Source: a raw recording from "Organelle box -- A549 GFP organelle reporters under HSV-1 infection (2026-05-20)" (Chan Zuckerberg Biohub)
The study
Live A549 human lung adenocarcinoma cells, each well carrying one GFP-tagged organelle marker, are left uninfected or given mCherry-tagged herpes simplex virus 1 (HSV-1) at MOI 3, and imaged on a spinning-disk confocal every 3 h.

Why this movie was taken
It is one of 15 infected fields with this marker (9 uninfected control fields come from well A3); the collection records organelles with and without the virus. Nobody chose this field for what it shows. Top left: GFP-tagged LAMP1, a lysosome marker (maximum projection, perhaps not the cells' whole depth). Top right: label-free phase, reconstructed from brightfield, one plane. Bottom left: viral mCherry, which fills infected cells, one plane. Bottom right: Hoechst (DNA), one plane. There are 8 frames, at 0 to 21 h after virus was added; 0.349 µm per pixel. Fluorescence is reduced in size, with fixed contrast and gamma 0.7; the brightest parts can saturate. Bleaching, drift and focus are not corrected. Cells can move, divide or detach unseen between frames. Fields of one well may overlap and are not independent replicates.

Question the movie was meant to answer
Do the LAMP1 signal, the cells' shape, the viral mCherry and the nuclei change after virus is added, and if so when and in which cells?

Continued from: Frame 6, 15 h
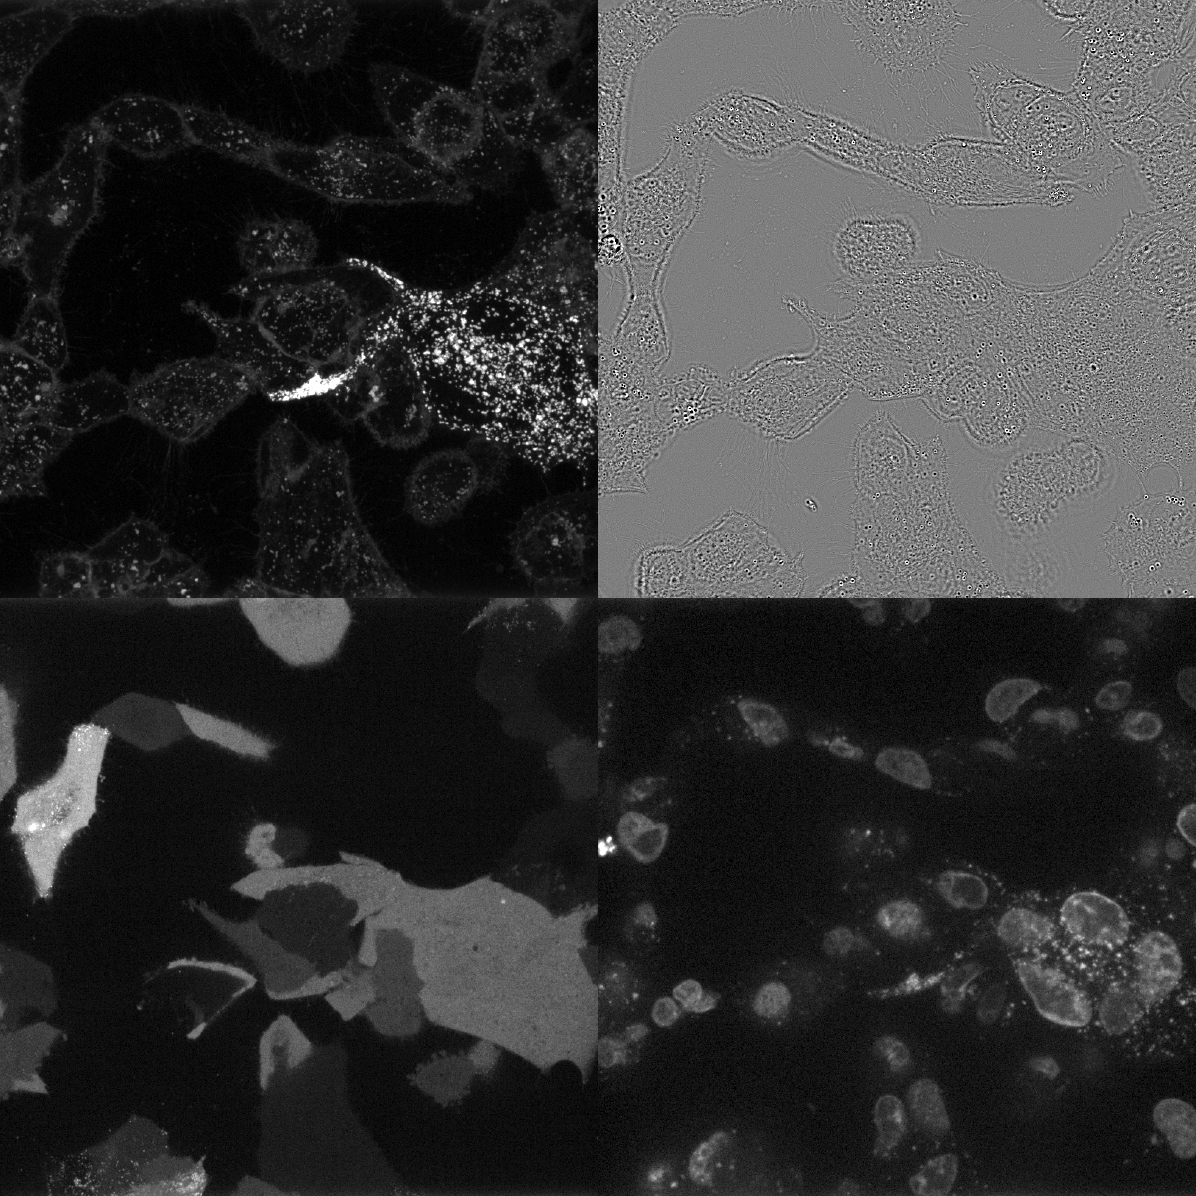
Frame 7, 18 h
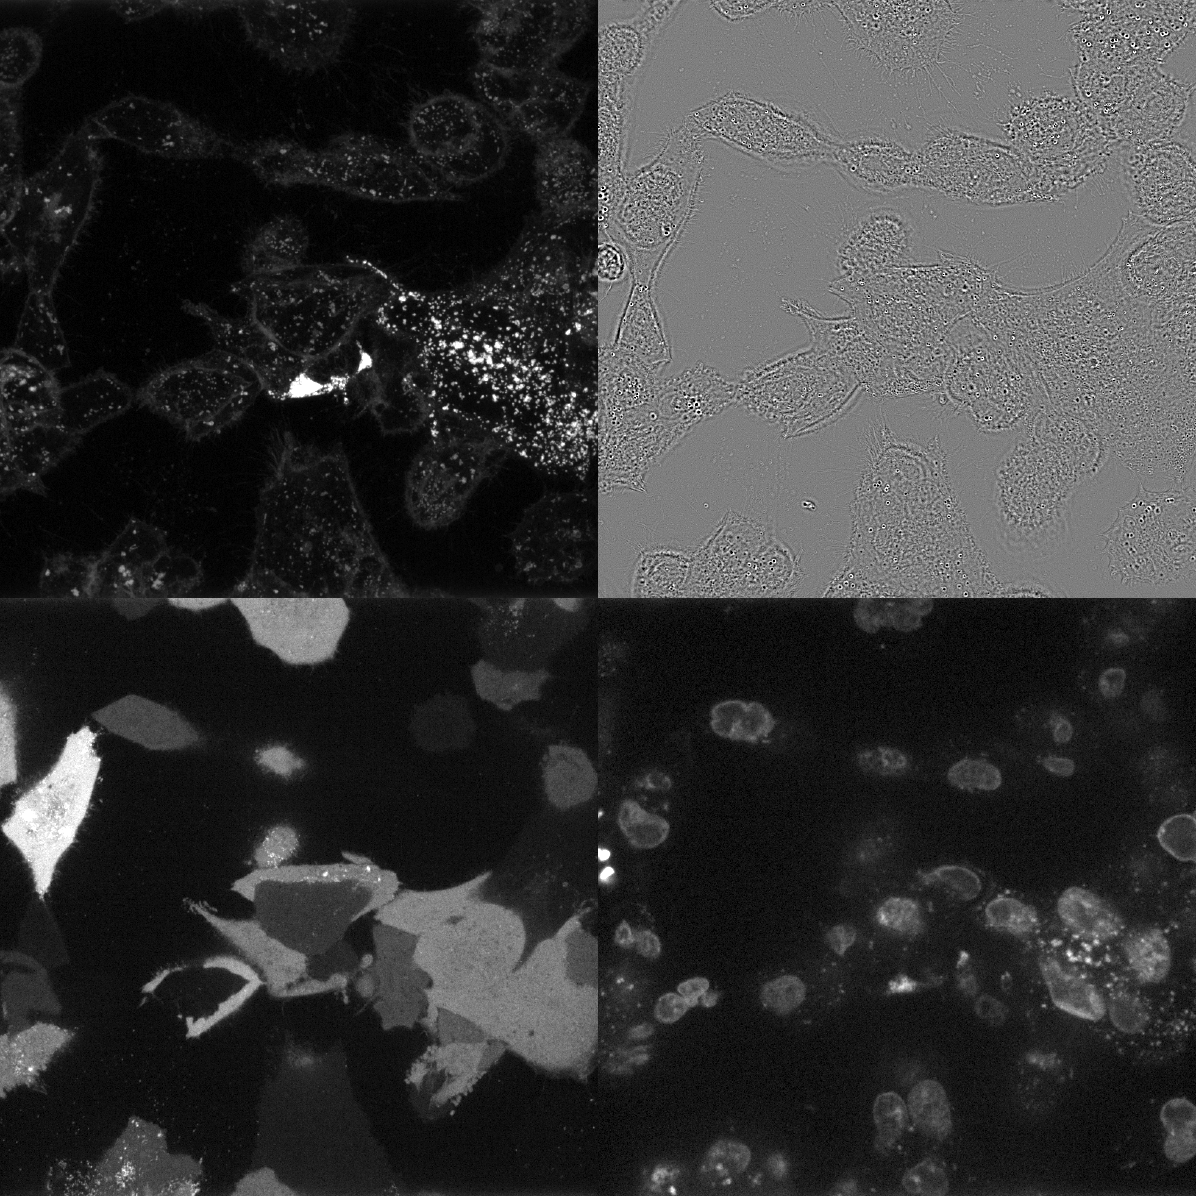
The multinucleate territory is now rearranging unevenly while infection advances. Its lower LAMP1-rich arm has condensed into a compact wedge and a smaller piece but keeps about nine-tenths of its LAMP1 signal. Both pieces look cut off from the main vesicle field, and small rounded mCherry bodies lie nearby, so the arm may be retracting or pinching off. The upper arm shows fewer bright vesicles. In the main body, bright LAMP1 vesicles have become sparser but not individually dimmer, which does not suit bleaching; neither arm gained signal, so transfer into them is not shown either, and vesicle loss or movement out of the projected depth is more likely. An mCherry-dim neighbour now indents the territory with a sharp border, although phase shows no gap, so these two have probably not mixed cytoplasm.

Viral protein keeps accumulating: the left-hand cell nears saturation, dim upper-right cells become clearer, and puncta appear in more cells. Tiny mCherry particles are also becoming common on the bare substrate, where none were detected up to 12 h; released virus or shed cell fragments could both produce them. An upper-chain cell has shortened, and a bright lower cell has blurred, probably lifting out of plane rather than losing mCherry. The dark-centred mCherry rim persists and brightens, supporting a cell wrapped around a still-negative neighbour. The condensed Hoechst body at the left edge persists beside a small, rounded, dense cell.

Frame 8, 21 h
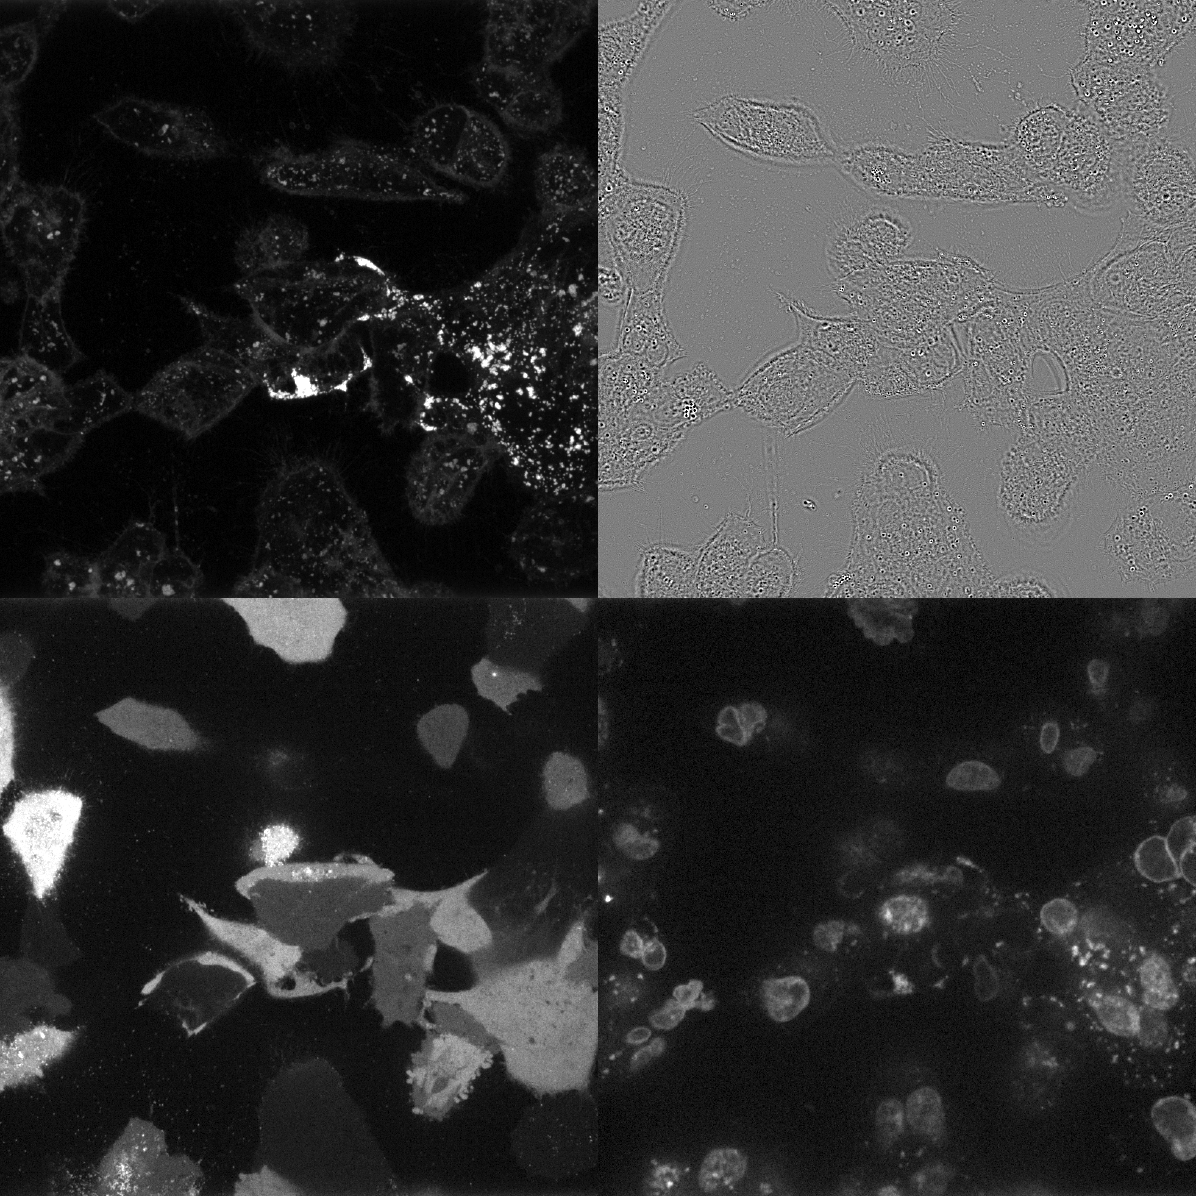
The multinucleate territory is losing its even contact with the substrate as infection advances. A bare hole has opened at its side, between the territory and a dimmer neighbour. A dim, streaked band separates an upper mCherry-bright lobe from the main body, yet the band is densely packed with LAMP1 vesicles, phase shows continuous material across it, and the nucleus there has blurred. It extends from the mCherry-dim neighbour that indented the territory at 18 h. The neighbour has therefore probably advanced beneath it and lifted it from the single mCherry plane; a real division into two is not shown. Contraction against remaining adhesions could open the hole.

LAMP1 vesicles have clumped: the main body holds fewer, slightly larger clusters of unchanged brightness, while bright vesicles reappear along the upper arm. The 18 h thinning there was therefore not lasting loss.

Within the dark-centred rim, a sharply rimmed nucleus now lies in focus. The weak interior mCherry is no higher above background than at 18 h, so either the wrapped neighbour has reached viral replication or the wrapping cell's own nucleus has come into plane.

Elsewhere, three sharply rimmed nuclei abut at the right edge in an area with almost no in-plane mCherry, so reporter level is a poor guide to nuclear stage. The left-hand cell has retracted from the upper chain, a small rounded cell has brightened strongly with puncta, and one chain cell's mCherry faded as its nucleus blurred, probably by leaving the plane. mCherry particles on the bare substrate have more than doubled in number since 18 h.

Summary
LAMP1 marks lysosomes, whose position depends on microtubules and on the space the cell gives them. HSV-1 uses the nucleus to transcribe and replicate its genome, and its proteins disturb adhesion, the cytoskeleton and chromatin. At 0–3 h these A549 cells formed a flat sheet with scattered lysosomes and textured nuclei, while one unusual cell was already packed with LAMP1 vesicles. By 6 h cells were pulling apart, and a faint mCherry haze filled the lysosome-rich cell. By 9 h mCherry was clear in some cells, and some nuclei had bright rims and dim interiors, consistent with replication compartments displacing chromatin. The lysosome-rich territory then held five or six nuclei, through fusion or because a giant multinucleate cell respread. From 12 to 21 h viral protein rose at staggered times, the sheet shrank to chains and islands, and ordinary lysosomes coarsened. The multinucleate territory's vesicles dispersed, crowded into its arms and finally clumped, while a neighbour probably pushed beneath it. mCherry particles appeared on the bare substrate from 15 h. Many cells remained attached to the end.

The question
Largely answered for timing. Cell shape changes first: gaps appear at 6 h (about 3% of the field) and reach roughly 30–40% by 18–21 h, beside mCherry-positive and apparently negative cells. Two other infected fields did the same, while three uninfected fields closed their gaps and gained nuclei, which makes imaging stress an unlikely cause; but they began sparser, so a dense uninfected sheet is still needed as a matched control. Viral mCherry is absent at 0–3 h, faint in one cell at 6 h, clear by 9 h, and then spreads and brightens unevenly. Nuclei become smoother and rimmed from 9 h, mostly in positive cells, but some strongly rimmed nuclei lie where in-plane mCherry is almost absent, and focus loss hides many. Hoechst dims by about half here and by about a fifth to a third in uninfected fields, so only part of that loss could be viral. LAMP1 changes most in the unusual territory, from before infection could be seen. In ordinary cells puncta also become sparser, but they thin out in uninfected fields too; coarsening, apparent at 9 h and clear by 15 h, occurs in all three infected fields and in none of the controls examined. Order in time does not prove that virus caused each change in each cell.

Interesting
1. The lysosome-rich territory is multinucleate by 9 h. Fusion is possible, but clustered nuclei and a larger lysosome-rich area at 0 h fit a giant cell that contracted and respread. My confidence in fusion is low to moderate. Co-culturing cells with two cytoplasmic labels, with z-stacks and a fusion-deficient gB or gH mutant added after entry by complemented virus, would test this.

2. Sheet retraction precedes clear mCherry and includes negative cells. Early viral proteins may act before the reporter is detectable, or neighbours' tension may spread. I am sure of the order, and the uninfected fields make a general culture or imaging stress less likely. UV-inactivated virus, density-matched uninfected wells and ICP4 staining at 6 h would separate the rest.

3. From 15 h an mCherry-bright rim surrounds a dim cell body, in which a sharply rimmed nucleus comes into focus at 21 h. An infected cell is probably draped around a neighbour; whether that neighbour was later infected is unresolved, because its weak mCherry did not rise above background between 18 and 21 h. Frequent z-stacks would test the wrapping; neutralising antibody, which blocks free virus, would help test the route.

4. mCherry particles collect on the bare substrate from 15 h in all three infected fields and in no control examined. They may be released virus or shed cell fragments; staining for capsid and membrane would separate these.

